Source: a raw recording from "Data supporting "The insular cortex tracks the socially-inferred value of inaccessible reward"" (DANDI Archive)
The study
Male mice learned that a cue predicts a chocolate milkshake, then got the cue with the reward out of reach while three, one or no other mice could take it. A test with innocuous and painful stimuli followed. The authors ask how the anterior insular cortex represents a reward only others can reach, and whether exclusion changes responses to pain.

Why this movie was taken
It is one of many recordings, not chosen for what it shows, and may be uneventful. Awake wild-type C57BL/6J male Cage20-M3 (highest social rank), after exclusion with three other mice having access. One-photon miniscope through a GRIN lens; GCaMP7f brightens when neurons are active. Left: fluorescence. Right: dF/F of the same field against each pixel's 25th percentile in this clip, black -4.4% to white +46.8%. The clip covers 0 to 59.7 s, 6.2 min into a 21 min recording; 200 frames about 0.3 s apart, each averaging 3 raw frames. Pressure with a 2.0 g von Frey filament at 14.8 s (may be approximate). Scale not recorded; orientation uncertain. Stored motion-corrected, 8-bit and apparently spatially filtered: dF/F is only relative, and dark halos may be artefacts. No bleaching correction by us.

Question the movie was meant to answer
Does activity in the anterior insular cortex change around the filament stimulus, and if so where and when?

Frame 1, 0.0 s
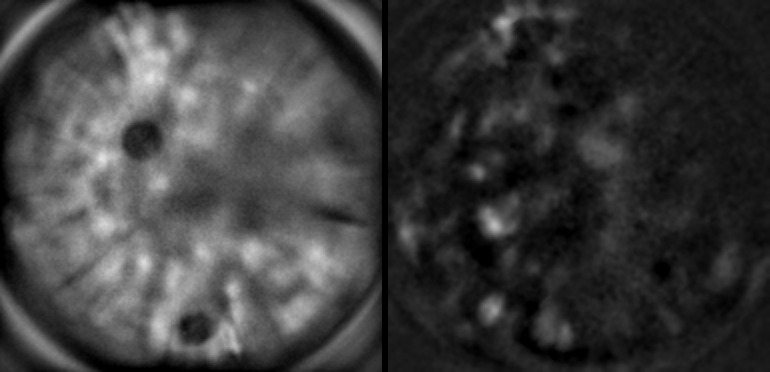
The anterior insular cortex of this awake mouse is active before any touch, with a scattered minority of its neurons carrying raised calcium. The insula receives thalamic and amygdalar input about taste, body state and pain, and in other work its neurons respond to both noxious and rewarding events. Here GCaMP7f reports firing indirectly: spikes open voltage-gated calcium channels, calcium binds the sensor, and the signal outlasts the spikes by hundreds of milliseconds or more. Neurons, their out-of-focus neighbours and neuropil all contribute to the fluorescence, while the thin dark streaks crossing the tissue are probably blood vessels absorbing light.

In dF/F, several compact, roughly soma-like spots stand well above their own baseline, mostly on the side of the field with the two round dark spots, and the strongest in the close-up may be two or more overlapping cells. A broader, dimmer patch nearer the centre is more likely deeper cells or neuropil. Much of the opposite side stays near baseline, although it fluoresces, so resting brightness there does not mean firing.

The 2.0 g filament, still about 15 s away, will push on skin mechanoreceptors and possibly nociceptors. This spontaneous activity, perhaps tied to movement or arousal, is what any response must exceed.

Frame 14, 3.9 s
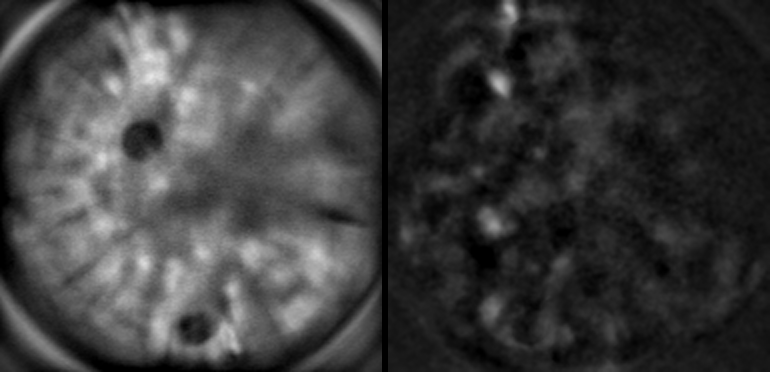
Insular neurons keep firing at different times about 11 s before the filament, so this is ongoing activity rather than a touch response. One compact, soma-sized source beside the bright cluster, above the upper round dark spot, is at baseline at 3.0 s, starts to brighten by 3.3 s and is strongly lit at 3.9 s, and it also stands out in raw fluorescence. So quick a rise probably reflects a spike burst loading one neuron with calcium.

Sources near the field edge and on the opposite side had brightened by 1.8 s; the first stays raised while the second fades. Another, at the dark spot's rim, peaks near 1.2 s and declines over 2 to 3 s, as expected while calcium is pumped out and leaves GCaMP7f. Low resting light there inflates dF/F, and slight rim movement could contribute.

The possible multi-cell source stays raised but weakens slightly, suggesting continued firing or slow calcium clearance. The staggered timing argues against a single field-wide arousal or movement signal.

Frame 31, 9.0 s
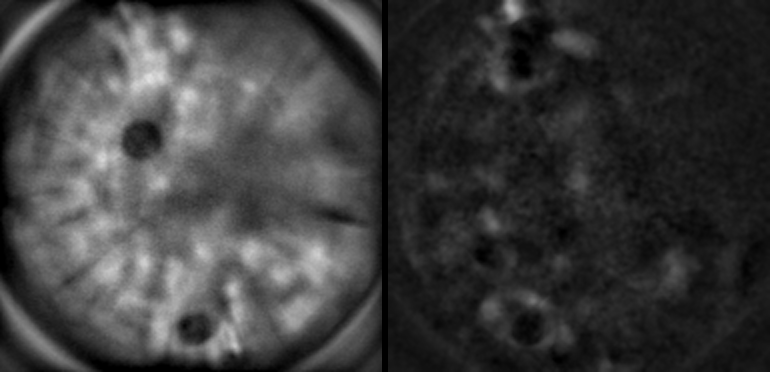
Insular activity passes from one small set of neurons to another, still about 6 s before the filament. The neuron that lit up at 3.9 s peaks by about 4.2 s, then fades steadily to about half by 9.0 s, and its spot is also less distinct in raw fluorescence. In mouse visual cortex jGCaMP7f signals usually halve within a few tenths of a second after a stimulus ends [PMC10060165], so so slow a fall needs something else: tapering firing, slow calcium clearance, or a slow tail common to this preparation. The possible multi-cell source also declines gradually.

Meanwhile, an elongated source across the bright cluster rises from 4.8 s, is strong by 6.6 s and stays raised, so it is probably one or more neurons that keep firing. By 9.0 s a dimmer, broader source has appeared on the opposite side, while the diffuse central patch has weakened.

A faint ring surrounds a darkening patch beside the lower dark spot, not the spot itself, and the dark area in the bright cluster deepens. Both could be filtering or slight focus shift, so they are weak evidence for inhibition or firing.

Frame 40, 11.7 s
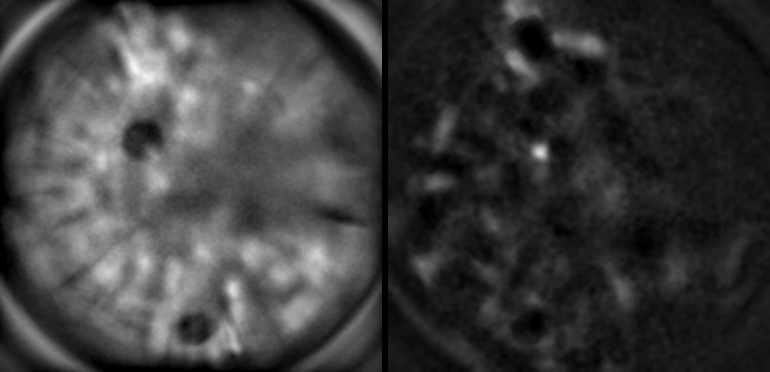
Several insular sources brighten within about 1.5 s, about 3 s before the listed touch. About ten sources switch on together where about four would be expected by chance timing, so this is more coordinated than the earlier one-by-one activity. It could reflect shared input during movement, arousal or the experimenter's approach, though behaviour is not shown.

The strongest is a compact, soma-sized source at the upper dark spot's rim, faint at 10.2 s, clear by 10.8 s and still strong at 11.7 s. It sits where the rim source peaked near 1.2 s, so the same neuron has probably fired again, this time harder. Fluorescence also fills a notch there in the raw image, although low resting light inflates its dF/F.

The elongated source beside the bright cluster strengthens, and another switches on across the dark gap by 10.8 s. Peripheral sources follow by 11.4 to 11.7 s. The opposite-side source dims until about 11.4 s, then starts to recover as another joins it. The elongated shapes may come from GRIN-lens aberration. Dark patches beside the new sources fit a filtering halo, since the field as a whole barely moves, so inhibition is not established.

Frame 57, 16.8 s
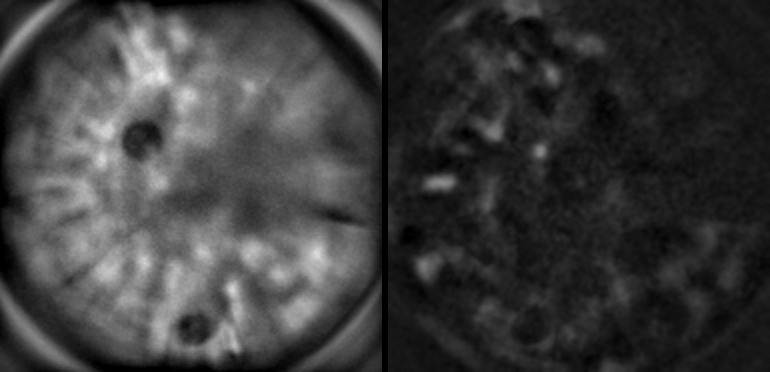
The insula shows no obvious field-wide response in the first 2 s after the listed touch; instead, a coordinated rise that began near 11 s is dying away. Before the touch that rise still spreads: an edge source, another below the upper dark spot and opposite-side sources brighten between 11.7 and 13.5 s, and the active share of the field roughly doubles from its level at 9 s to about 6% near 12.6 s. It is already falling when the filament is listed. The neuron at the upper dark spot's rim and the sources beside the bright cluster fade slowly through the touch. The edge source peaks near 13.5 s and stays lit, so its signal cannot be credited to the filament.

A few sources do rise around or after the touch. An edge source that was already lit re-brightens slightly between 14.4 and 15.3 s, too close to the listed time to say which came first. A small one at the cluster's margin appears by 15.9 s, and a stronger one outside the upper dark spot is absent at 15.9 s but clear at 16.8 s. Touch input usually reaches cortex within tenths of a second, so these later onsets better suit withdrawal, arousal or evaluation, although timing is approximate. New onsets are no more frequent than usual for this clip, so spontaneous firing looks just as likely.

The dark area in the cluster lightens as its neighbours dim, favouring a filtering halo over inhibition.

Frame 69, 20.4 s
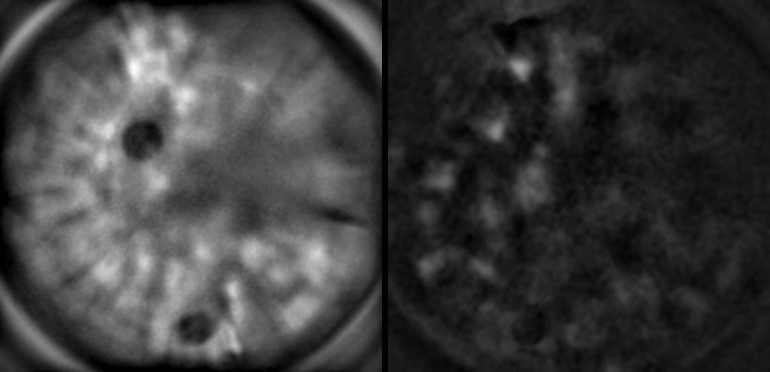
Insular activity moves to another set of neurons about 4 to 6 s after the listed touch, as earlier sources fade. The neuron at the upper dark spot's rim, active since about 11 s, declines to a faint remnant. That many-second decay far outlasts GCaMP7f kinetics, so firing may have tapered or calcium cleared slowly; most sources here fade this slowly, so the decay alone cannot tell which.

Just beyond it, a broader source emerges at 18.6 s, builds until 19.8 s and then holds. Its soft outline suggests deeper neurons, several overlapping cells or neuropil. A compact, soma-sized source in the bright cluster climbs from 19.2 s, close to where one was lit near 11 s, and an elongated one beside it appears mostly between 19.8 and 20.4 s. The source outside the upper dark spot that lit just after the touch dims, then re-brightens by 20.4 s, as expected if that neuron resumes firing.

Sensor delay cannot explain such late onsets. Withdrawal, arousal or evaluation of the touch could, but the similar pre-touch rise near 11 s makes spontaneous activity equally plausible. The opposite side shows little clear change.

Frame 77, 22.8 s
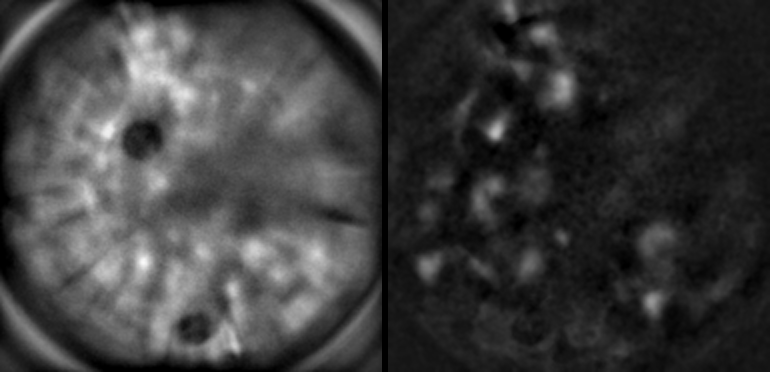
Insular neurons on both sides of the field become active together about 6 s after the listed touch, the most coordinated rise since about 11 s. The active share of the field roughly doubles to about 7%, only a little above the pre-touch rise. Between 20.7 and 21.3 s, the source beside the upper dark spot climbs to a peak, also visible in raw fluorescence, and two sources switch on in the opposite side, quiet for the last few seconds. The elongated source near the bright cluster intensifies into a more compact one, probably as one neuron or a few close neighbours outshine the diffuse signal.

Recruitment then continues: a curved source, perhaps several adjacent cells, builds by 21.9 s, and another appears by 22.5 s between the two dark spots. Meanwhile the compact cluster source and central patch fade, so this is not uniform brightening.

Shared input during movement, arousal or delayed evaluation could explain the near-synchrony, but the similar pre-touch rise means it cannot be assigned to the filament. Faint arcs appear near the field edge, but the field as a whole barely moves, so displacement cannot account for the strong sources.

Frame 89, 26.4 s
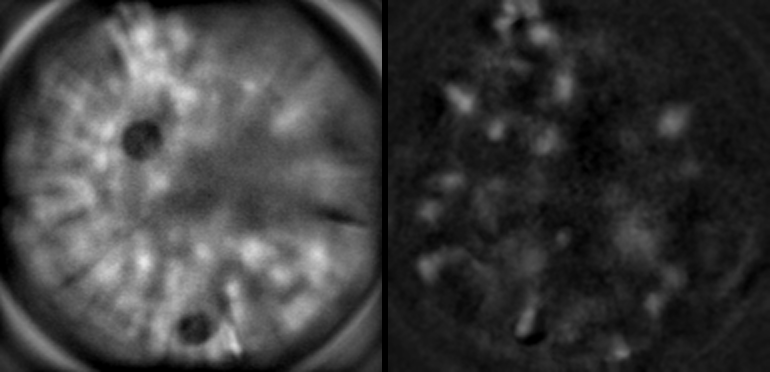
The group of insular neurons recruited near 21 s quiets over several seconds while other neurons take over, now about 11 s after the listed touch. The source beside the upper dark spot keeps fading steadily, as do the curved source and the one near the bright cluster, as expected if firing tapers and calcium clears.

On the opposite side, a broad source emerges by 23.4 s, builds to about 25.2 s and holds. It also brightens in raw fluorescence, so one or a few neurons there probably keep firing. Nearby, a ring-like source gives way to a diffuse glow, perhaps deeper cells or neuropil. By 26.4 s a source near the upper dark spot's rim has risen, and a compact one farther out has appeared within 0.6 s.

Beside the lower dark spot, an elongated source brightens gradually from about 24.5 s and stays lit, with a dark edge on one side. The field as a whole hardly moves, so this is more likely a neuron becoming active beside a filtering halo than displaced tissue. Such late, staggered turnover resembles pre-touch activity and gives little evidence of a filament response.

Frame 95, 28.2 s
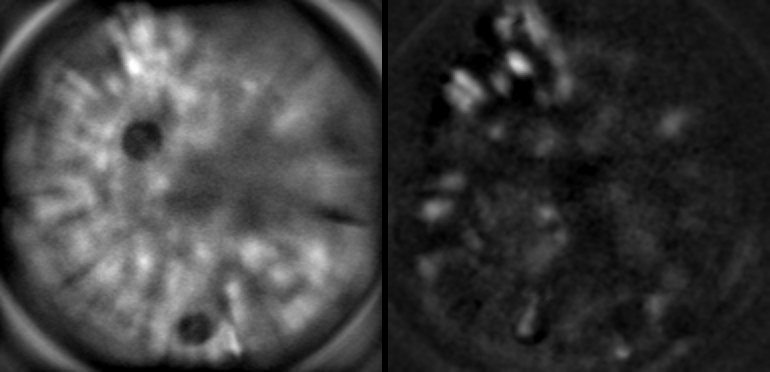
Insular activity concentrates in the bright cluster and tissue just outside the upper dark spot, about 12 to 13 s after the listed touch. One compact, soma-sized source in the cluster appears by 26.7 s and climbs steadily to 28.2 s, also brightening in raw fluorescence. It sits where a source lit near 11 s, so a neuron active before the touch is probably firing repeatedly again. The neuron that lit at 3.9 s also appears to return, peaking by 27.0 s and then fading. The source farther out strengthens by 26.7 s, then gains parallel bands from 27.3 s. These could be neighbouring cells or processes, but edge aberration and filtering can also stripe a source.

The dark patch between these sources drops to the display floor around 26.7 s, just as several of its neighbours brighten together, which fits a filtering halo; inhibition remains unproven.

Elsewhere, the broad opposite-side source and the diffuse patch beside the dark spot fade, while an edge source strengthens and a small central one emerges by 28.2 s. Several onsets fall within about a second, but this late, local recruitment does not resemble a direct touch response.

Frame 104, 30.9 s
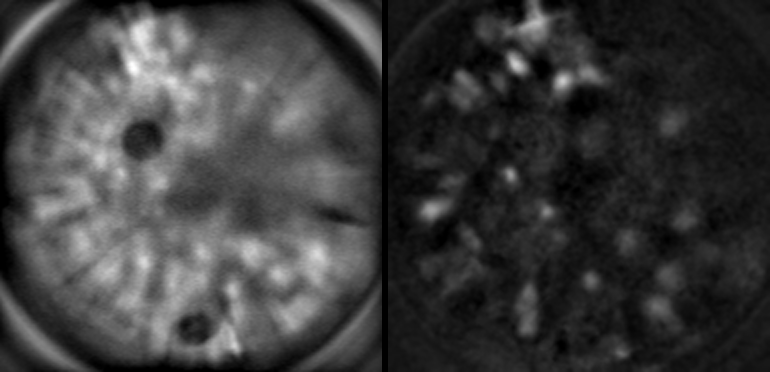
Insular activity spreads out again about 14 to 16 s after the listed touch. The compact neuron in the bright cluster and the banded source farther out dim slowly, probably as firing tapers or calcium clears. At the cluster's inner margin, a weak source becomes compact by 30.0 s, and by 30.9 s it is strong with a fainter companion and also brighter in raw fluorescence, so one neuron and perhaps a neighbour are probably firing repeatedly. Below the upper dark spot, one small soma-sized source peaks near 29.1 s and fades slowly while another climbs from about the same time.

On the opposite side, several modest sources appear one after another from about 28.5 s. This stagger suggests local firing or loosely shared input rather than one time-locked touch response. The source beside the lower dark spot stays lit and begins to strengthen at the end.

A new dark patch forms beneath the new source as it brightens, which again suggests a filtering halo.

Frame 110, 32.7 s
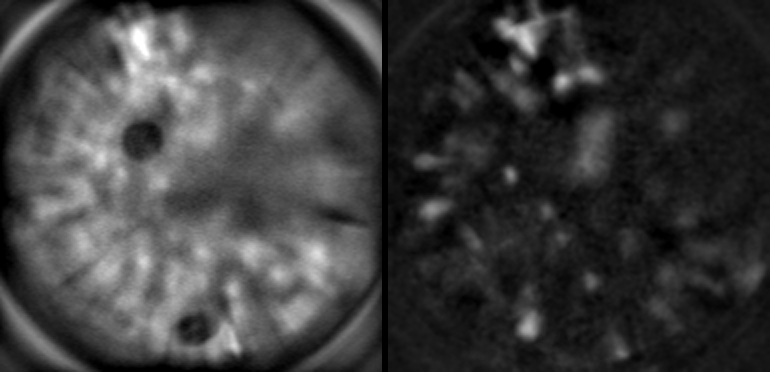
Several insular sources brighten together around 31 s, 16 to 18 s after the listed touch, and the field's average signal reaches its highest level so far. In the bright cluster, a source farther out doubles to become the strongest in the field, also in raw fluorescence, and the source beside the lower dark spot more than doubles, so neurons at both places are probably firing repeatedly. The paired sources at the cluster's inner margin peak and then dim slightly.

A faint patch between the upper dark spot and the field centre brightens from about 31.2 s and builds to 32.7 s as a soft-edged, elongated signal far larger than the nearby soma-sized sources. It probably sums deeper, out-of-focus neurons or neuropil with a shared rise in input, rather than one cell firing. Slight tissue displacement around this time could sharpen edges but is too small to produce it.

Meanwhile the compact neuron active since 26.7 s keeps fading. An oblique source between the cluster and the dark spot emerges from 31.8 s, and a small one appears at the near edge by 32.7 s. On the opposite side, several modest sources fade while one near the edge rises. Coordination this late favours recurring shared input or ongoing activity over a filament response.

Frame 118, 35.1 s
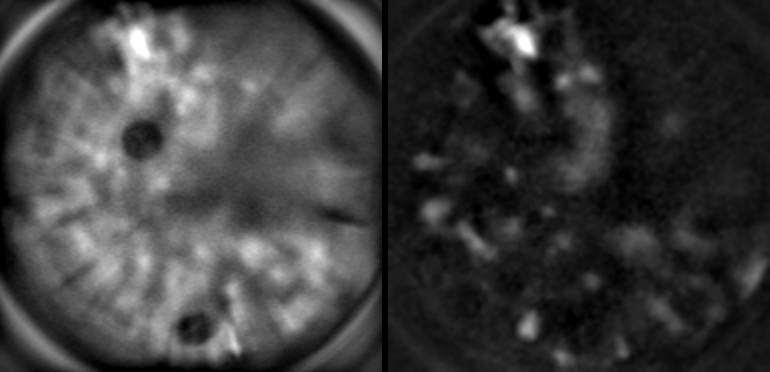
The broad insular signal between the upper dark spot and the field centre changes shape 18 to 20 s after the listed touch. Its lower end extends toward the dark spot from about 33.9 s, and its upper end reaches toward the paired sources by 34.8 s, leaving a dimmer crescent by 35.1 s. A single defocused neuron firing more or less should mainly change brightness, so deeper cells or neuropil at the ends probably became active as the middle subsided. A slow glial calcium wave is possible if glia express the sensor, and a weakening filter halo around the fading pair could help uncover the upper arm.

In the bright cluster, one source intensifies by 33.6 s and stays near the top of the scale, also brightening in raw fluorescence, as expected from sustained firing. Toward the opposite side, a curved source fades after 34.2 s, while an oblique source and a broader one strengthen by 34.8 s. This separate timing still favours ongoing activity over a filament response.

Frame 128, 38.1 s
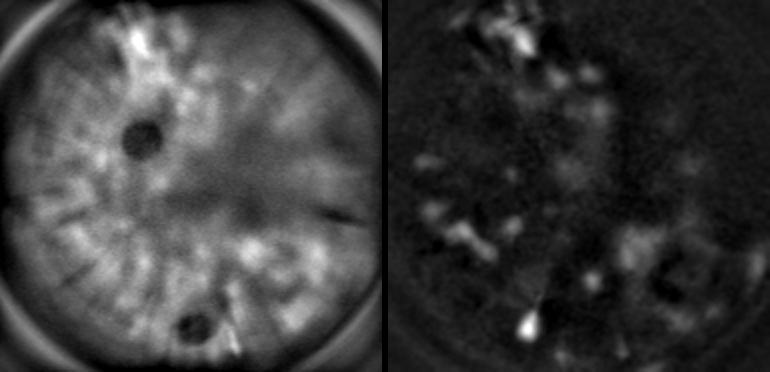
The insula recruits a new broad source on the opposite side about 21 s after the listed touch. It brightens sharply between 35.1 and 36.0 s, then fades slowly. That fast-rise, slow-fall course fits a neuron firing a burst, while its soft, rounded outline, far wider than the soma-sized sources, suggests a deeper cell out of focus or several cells active together.

The crescent near the centre breaks into separate upper and lower remnants as its middle fades, supporting several sources over one defocused neuron and giving no sign of a travelling wave. Other neurons strengthen: a branched source, probably adjacent cells, intensifies by 36.0 s, and the compact one beside the lower dark spot, already lit since about 31 s, climbs again from 36.3 s to nearly double by 38.1 s, so it has probably resumed strong firing. Meanwhile, the bright-cluster source dims.

By 38.1 s new dark patches and altered outlines appear in several places. The field as a whole barely moves, so filtering beside bright sources is likelier than tissue shift. This scattered turnover still favours ongoing activity over a filament response.

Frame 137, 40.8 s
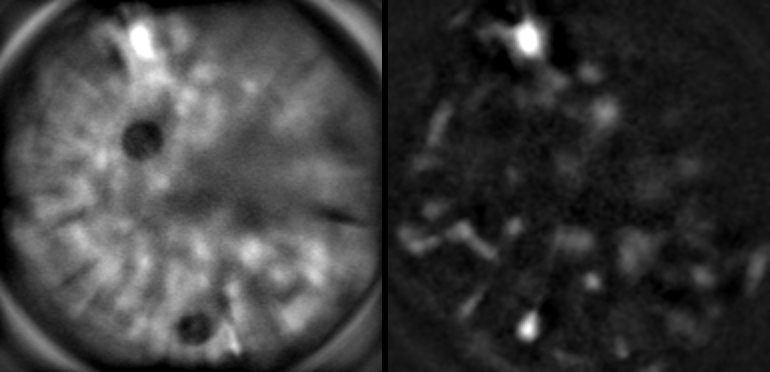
Several insular neurons become active within about a second, roughly 25 s after the listed touch, in a loosely coordinated rise like those near 11 and 21 s. In the bright cluster, the signal that had been dimming re-brightens from about 39.6 s and reaches the top of the scale by 40.8 s, with a matching rise in raw fluorescence. Its outline broadens and its centre shifts by up to a third of a soma-sized spot's width, so an overlapping neighbour has probably started firing strongly, with or without the first neuron resuming. Dark surroundings deepen alongside it, consistent with a filtering halo.

Elongated sources emerge near the field edge from 39.6 s, and the branched source gains an outer arm by 40.2 s. That later onset supports separate neighbouring cells, although aligned processes remain possible. A diffuse central source also appears, while the crescent's upper remnant becomes compact as its lower one fades.

Shared arousal or movement could recruit these cells, but recurrence before and long after touch favours ongoing network activity over a filament response.

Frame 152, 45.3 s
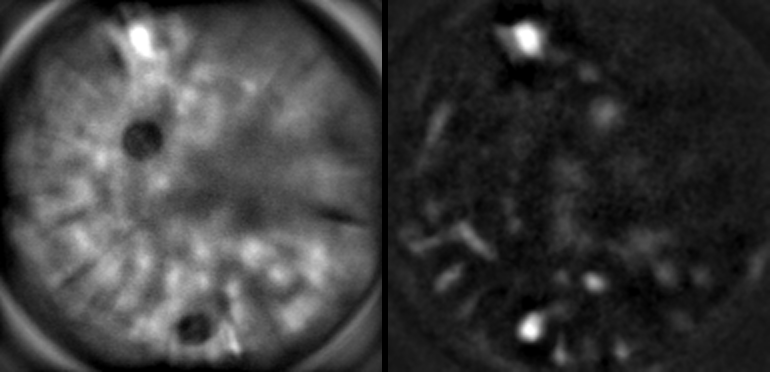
Strong insular activity is now sustained in a few neurons while weaker sources turn over, about 26 to 30 s after the listed touch. The bright-cluster source stays at the top of the display scale for more than 4 s, although clipping hides further rises or falls. The compact source beside the lower dark spot holds, then brightens again by about a quarter between 44.1 and 45.0 s. Calcium that rises again from so high a level needs renewed firing, not just slow clearance.

On the opposite side, a soma-sized source emerges by 41.4 s, peaks around 42.3 to 42.6 s and then dims slowly, as expected from a burst that tapers. It lies where a source rose near 13 s, before the touch, so the same neuron has probably fired again. Its compact neighbour toward the lower dark spot weakens slightly, then re-brightens by 45.3 s. The branched source's outer arm fades more than its inner one, further supporting separate cells.

The crescent's upper remnant, now compact, brightens to about 42 s and then fades, while diffuse central patches reshape and weaken, probably as deeper cells or neuropil inputs change. A new elongated source near the edge appears from 44.7 s. These largely independent time courses again resemble ongoing activity, not a filament response.

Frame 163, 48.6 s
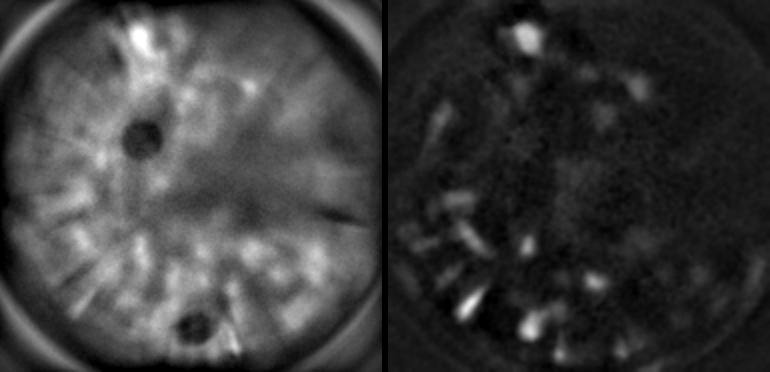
Several insular neurons become active within about 2 s, some 32 to 34 s after the listed touch, while the strongest earlier ones begin to quiet. A source beside the branched one emerges by 46.5 s and levels off after 47.4 s. Between 46.8 and 47.4 s, an elongated source near the field edge and a compact, soma-sized one closer to the centre both switch on. They climb until 48.6 s and brighten in raw fluorescence too, so these neurons probably keep firing and accumulate calcium. On the opposite side, another source builds from about 46.5 s as its neighbour fades.

The bright-cluster source and the one beside the lower dark spot dim only slowly, suggesting tapering rather than abruptly ended firing or slow calcium clearance. The oblique source next to the rising elongated one also fades, though a filtering halo may exaggerate this.

No more sources switch on together here than chance timing would give, so shared input is not needed to explain them. Onsets this late fit ongoing activity better than a filament response.

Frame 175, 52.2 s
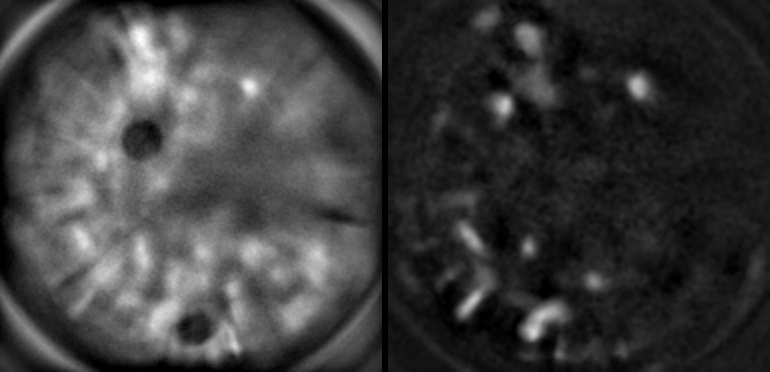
Insular activity moves back into the bright cluster and the tissue beside the upper dark spot, about 34 to 37 s after the listed touch. The cluster's long-active source dims while a broad, soft-edged one builds toward the dark spot from 50.4 s and holds after 51.0 s, with matching brightening in raw fluorescence. Deeper neurons or several overlapping cells probably began firing there. Beside it, a compact, soma-sized source appears by 51.0 s and climbs sharply by 52.2 s, suggesting a single neuron firing repeatedly.

On the opposite side, one neuron strengthens until about 51 s and stays bright as its neighbour fades. The source beside the lower dark spot gains an arm that brightens as the original part dims, which fits a second cell better than one neuron changing its firing, though slight tissue shift could contribute.

These local, staggered onsets again resemble ongoing activity rather than a filament response.

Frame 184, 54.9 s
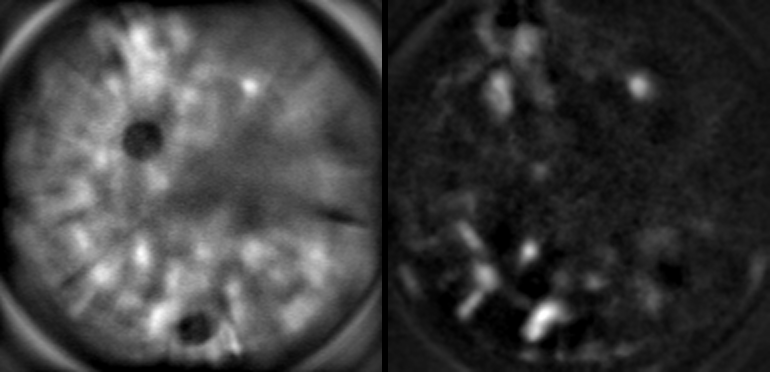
A second insular neuron joins the compact one beside the upper dark spot, about 37 to 40 s after the listed touch. A new lobe appears on the far side of that source by 53.1 s and matches or exceeds it by 53.4 s, as the original dims. It lies where a neuron lit at 3.9 s and again near 27 s, with much the same outline, so that neuron has probably fired once more. Both then fade slowly. The lobe fills a spot that was dark at 52.2 s, perhaps masked by a filtering halo. The broad source alongside fades gradually, as its deeper cells or neuropil probably quiet.

Beside the lower dark spot, the newer arm climbs by about half to become the brightest source in the field by 54 s, well above the older part, so a second neuron there probably fires strongly. The compact, soma-sized source near the branched group strengthens by 54.0 s, and a small one emerges toward the centre; both also brighten in raw fluorescence, supporting real firing. The branched source's junction brightens as its outer arm dims, again favouring separate cells.

By 54.9 s, arms and a dark patch near the bright cluster's edge, with faint patches across the field, suggest slight tissue shift. Such turnover gives no evidence of a filament response.

